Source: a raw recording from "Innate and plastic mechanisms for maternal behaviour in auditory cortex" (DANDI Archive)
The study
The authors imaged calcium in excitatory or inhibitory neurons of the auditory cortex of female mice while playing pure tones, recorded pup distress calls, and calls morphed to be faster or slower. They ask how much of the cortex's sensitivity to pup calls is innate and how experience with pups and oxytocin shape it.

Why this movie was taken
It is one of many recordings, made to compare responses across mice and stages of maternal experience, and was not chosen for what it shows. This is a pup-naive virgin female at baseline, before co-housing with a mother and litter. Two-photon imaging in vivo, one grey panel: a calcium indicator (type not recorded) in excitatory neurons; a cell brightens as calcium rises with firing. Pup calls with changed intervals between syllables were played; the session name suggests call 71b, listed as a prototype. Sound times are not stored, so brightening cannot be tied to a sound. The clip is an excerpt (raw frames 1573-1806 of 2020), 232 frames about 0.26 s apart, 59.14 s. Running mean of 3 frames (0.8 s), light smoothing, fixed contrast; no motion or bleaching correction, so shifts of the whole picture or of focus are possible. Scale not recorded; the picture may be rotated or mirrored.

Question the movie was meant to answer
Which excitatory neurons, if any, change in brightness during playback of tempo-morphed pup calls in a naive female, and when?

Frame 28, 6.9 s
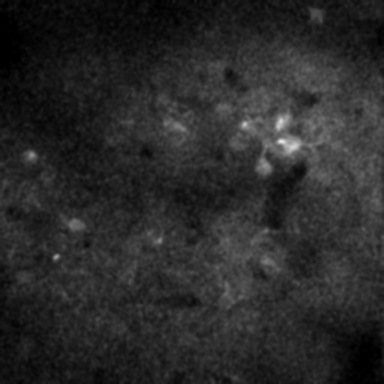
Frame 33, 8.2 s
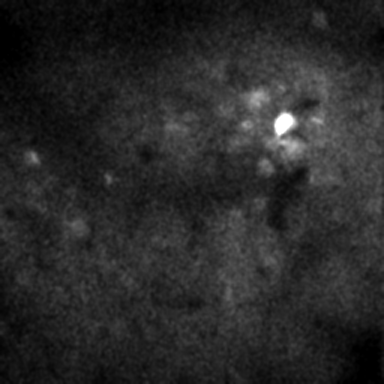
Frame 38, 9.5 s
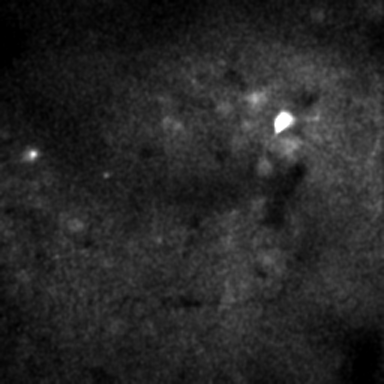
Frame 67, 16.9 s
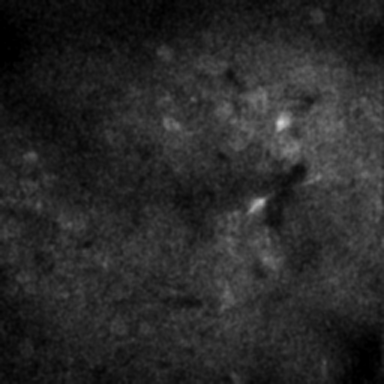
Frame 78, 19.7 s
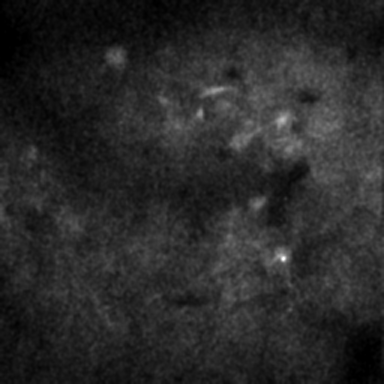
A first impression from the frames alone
A small cell or profile flashes six times at nearly constant ~10 s intervals, sometimes with a ring-shaped partner. Seen: the body is lit around 6.9, 18.4, 28.7, 38.7, 48.9 and 58.1-59.1 s and dim or absent in most frames between. The notes give peaks at 7.4, 17.7, 27.9, 38.4, 49.2 and 58.6 s, intervals of 9.4-10.8 s. A faint ring-shaped soma shows with it, for example at 18.4 and 48.9 s. Other cells fire irregularly and tissue slips do not follow this beat. Inference: repeated playback would explain it simply and would make this a reliable sound-driven neuron in a naive female. A slow intrinsic or physiological rhythm (arousal, vasomotion) is the alternative. The jitter of about half a second is comparable with the 0.8 s averaging.

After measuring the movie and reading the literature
A small cell fires on a likely sound schedule
In a mouse with no pup experience, one small auditory-cortex cell lit up on six of six beats of a roughly 10-second cycle, and because cells in another mouse hearing different sounds follow the same cycle, it is most likely the experiment's trial schedule rather than a rhythm of the brain.

The first reader saw a small body flash about every 10 s and guessed repeated playback. The flashing is real. The guess is the best explanation, but sound times are not stored, so its cause is inferred, and the cell's regularity did not repeat in a second clip.

What is seen: six calcium transients on six of six beats, 40.2 frames apart with about 2% spread. Random placement of the same transients never gave so good a fold. Image motion has no such beat, and averaging noise over three frames does not produce one. A discrete spot appears each time, including the first three beats, when the nearby compact soma is silent. A ring-shaped partner joins on four of six. Only 3 of 125 profiles lock strongly.

Why a trial schedule: in another mouse, hearing tone trains, the five most rhythmic profiles all choose exactly 40 frames, and 11 of the 14 best-folding ones rise within a frame of multiples of 40 counted from file start. The body here has the same phase. A second baseline clip of the same field shows this grid across its cells (p=0.004). File lengths also fit whole 40-frame trials plus a short remainder. An internal rhythm would not share period and phase with file start across animals.

What speaks against: the grid is significant in two of five other movies. It is borderline in a third (p=0.06) and absent in two, one of which has a near-40 beat at another phase. In the second clip of the same field this very body answers clearly on only 2 of 6 beats (p=0.07). It is therefore reliable in this excerpt, not shown to be reliable in general. A small field-wide rise accompanies the beats, so arousal or another trial-locked cue may contribute.

Place in the literature: trial-locked responses in naive females are what the study measured; the paper could not be opened. The nearest paper opened reports reliable rat cortical responses to vocalizations, also when sped up or slowed. What is left is one example cell.

A lead only: if the session name lists five tempos in cycling order, the cell answered all five, later for slower calls. The alignment was chosen afterwards, four of 120 orders do as well, and a fourth profile goes the other way. The full trace, which should hold 50 beats, and the stimulus order would settle it.

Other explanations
1. Slow intrinsic rhythm: about 3%. For: one clip alone cannot tell, and the body is irregular in the second clip. Against: same period and phase from file start in cells of a second animal.
2. Motion or focus: about 1%. For: motion explains 17% of variance. Against: no lag-40 motion and the rhythm survives regression.
3. Acquisition or averaging artefact, including breathing or heartbeat alias: about 3%. For: beats sit on multiples of the file frame number, and neuropil rises by a few per cent on beats. Against: discrete cells brighten with calcium-like decay; 3-frame averaging of noise does not give it. Breathing was not recorded.
4. Trial-locked cue other than the call (scanner or shutter noise, startle or arousal): about 15%, within trial locking. For: a small field-wide rise at beat onset, and behaviour is not stored. Against: only 3 of 125 ROIs lock strongly. Not excluded.
5. The body is part of the compact soma's dendrite: unlikely for the signal, as it flashes on beats 1-3 while that soma is silent. Whether it is a whole soma is not settled; no scale is stored.

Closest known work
Nearest opened: PMC4073926 (passages). Rat A1 units respond reliably to repeated ultrasonic vocalizations and to compressed and dilated versions, with higher response strength to originals. Same: reliable A1 responses that persist across tempo changes. Differs: rats, adult calls, spikes, whole-call x1.5 and x0.67. Left as new: only that one small excitatory profile in one naive female followed six successive trials.
PMC7677212 (not openable; abstract via the record): the source study; same class of measurement.
PMC2214813 (opened, passages): sounds strongly drive under 5% of neurons in awake rat auditory cortex. Same: few strong responders. Differs: rat, cell-attached, no pup calls.
PMC5830453 (opened, passages): pup-call responsive A1 neurons tagged in naive mice and mothers. Differs: Fos tagging and patch, no tempo morphs in the passages read.
PMC11538960 (opened, passages): two-photon responses to adult vocalizations in anaesthetised juvenile mice at 4 Hz.
PMC13321355 (opened, passages): brain-wide pup-call responses; no single-cell tempo data in the passages read.

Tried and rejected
Could not be run: alignment to sound onsets, silent control, full-length trace.
Came out against or weak: free event-phase test in the main movie not significant at 40 (z=0.1), though the fixed phase-0 test is (p=0.001). The body in the second NV54 clip: 2 of 6 beats clear, p=0.07, phase 0 ranks 5 of 40, autocorrelation 0.09, though its folding score peaks at 40 with R=0.42. No ROI there exceeds R=0.5 (0 of 144). NV36 (0 of 160), NV21 (0 of 192) and the later NV54 clip (0 of 170) have none either. NV36 has cells that fit other periods better (R up to 0.52 at 57), so a single R near 0.5 is not proof.
In the second NV54 clip, the body's waveforms three beats apart are the most alike (0.84, 0.81), which would suit three morphs, but this is two pairs. Its silence in the later NV54 tone clip (0 of 5) is not evidence of call selectivity, since focus, session and stimulus all differ; a check's nearest ROI there is 9.9 px away.
The earlier wording that the body rises on every beat of the second clip was too strong and is withdrawn.

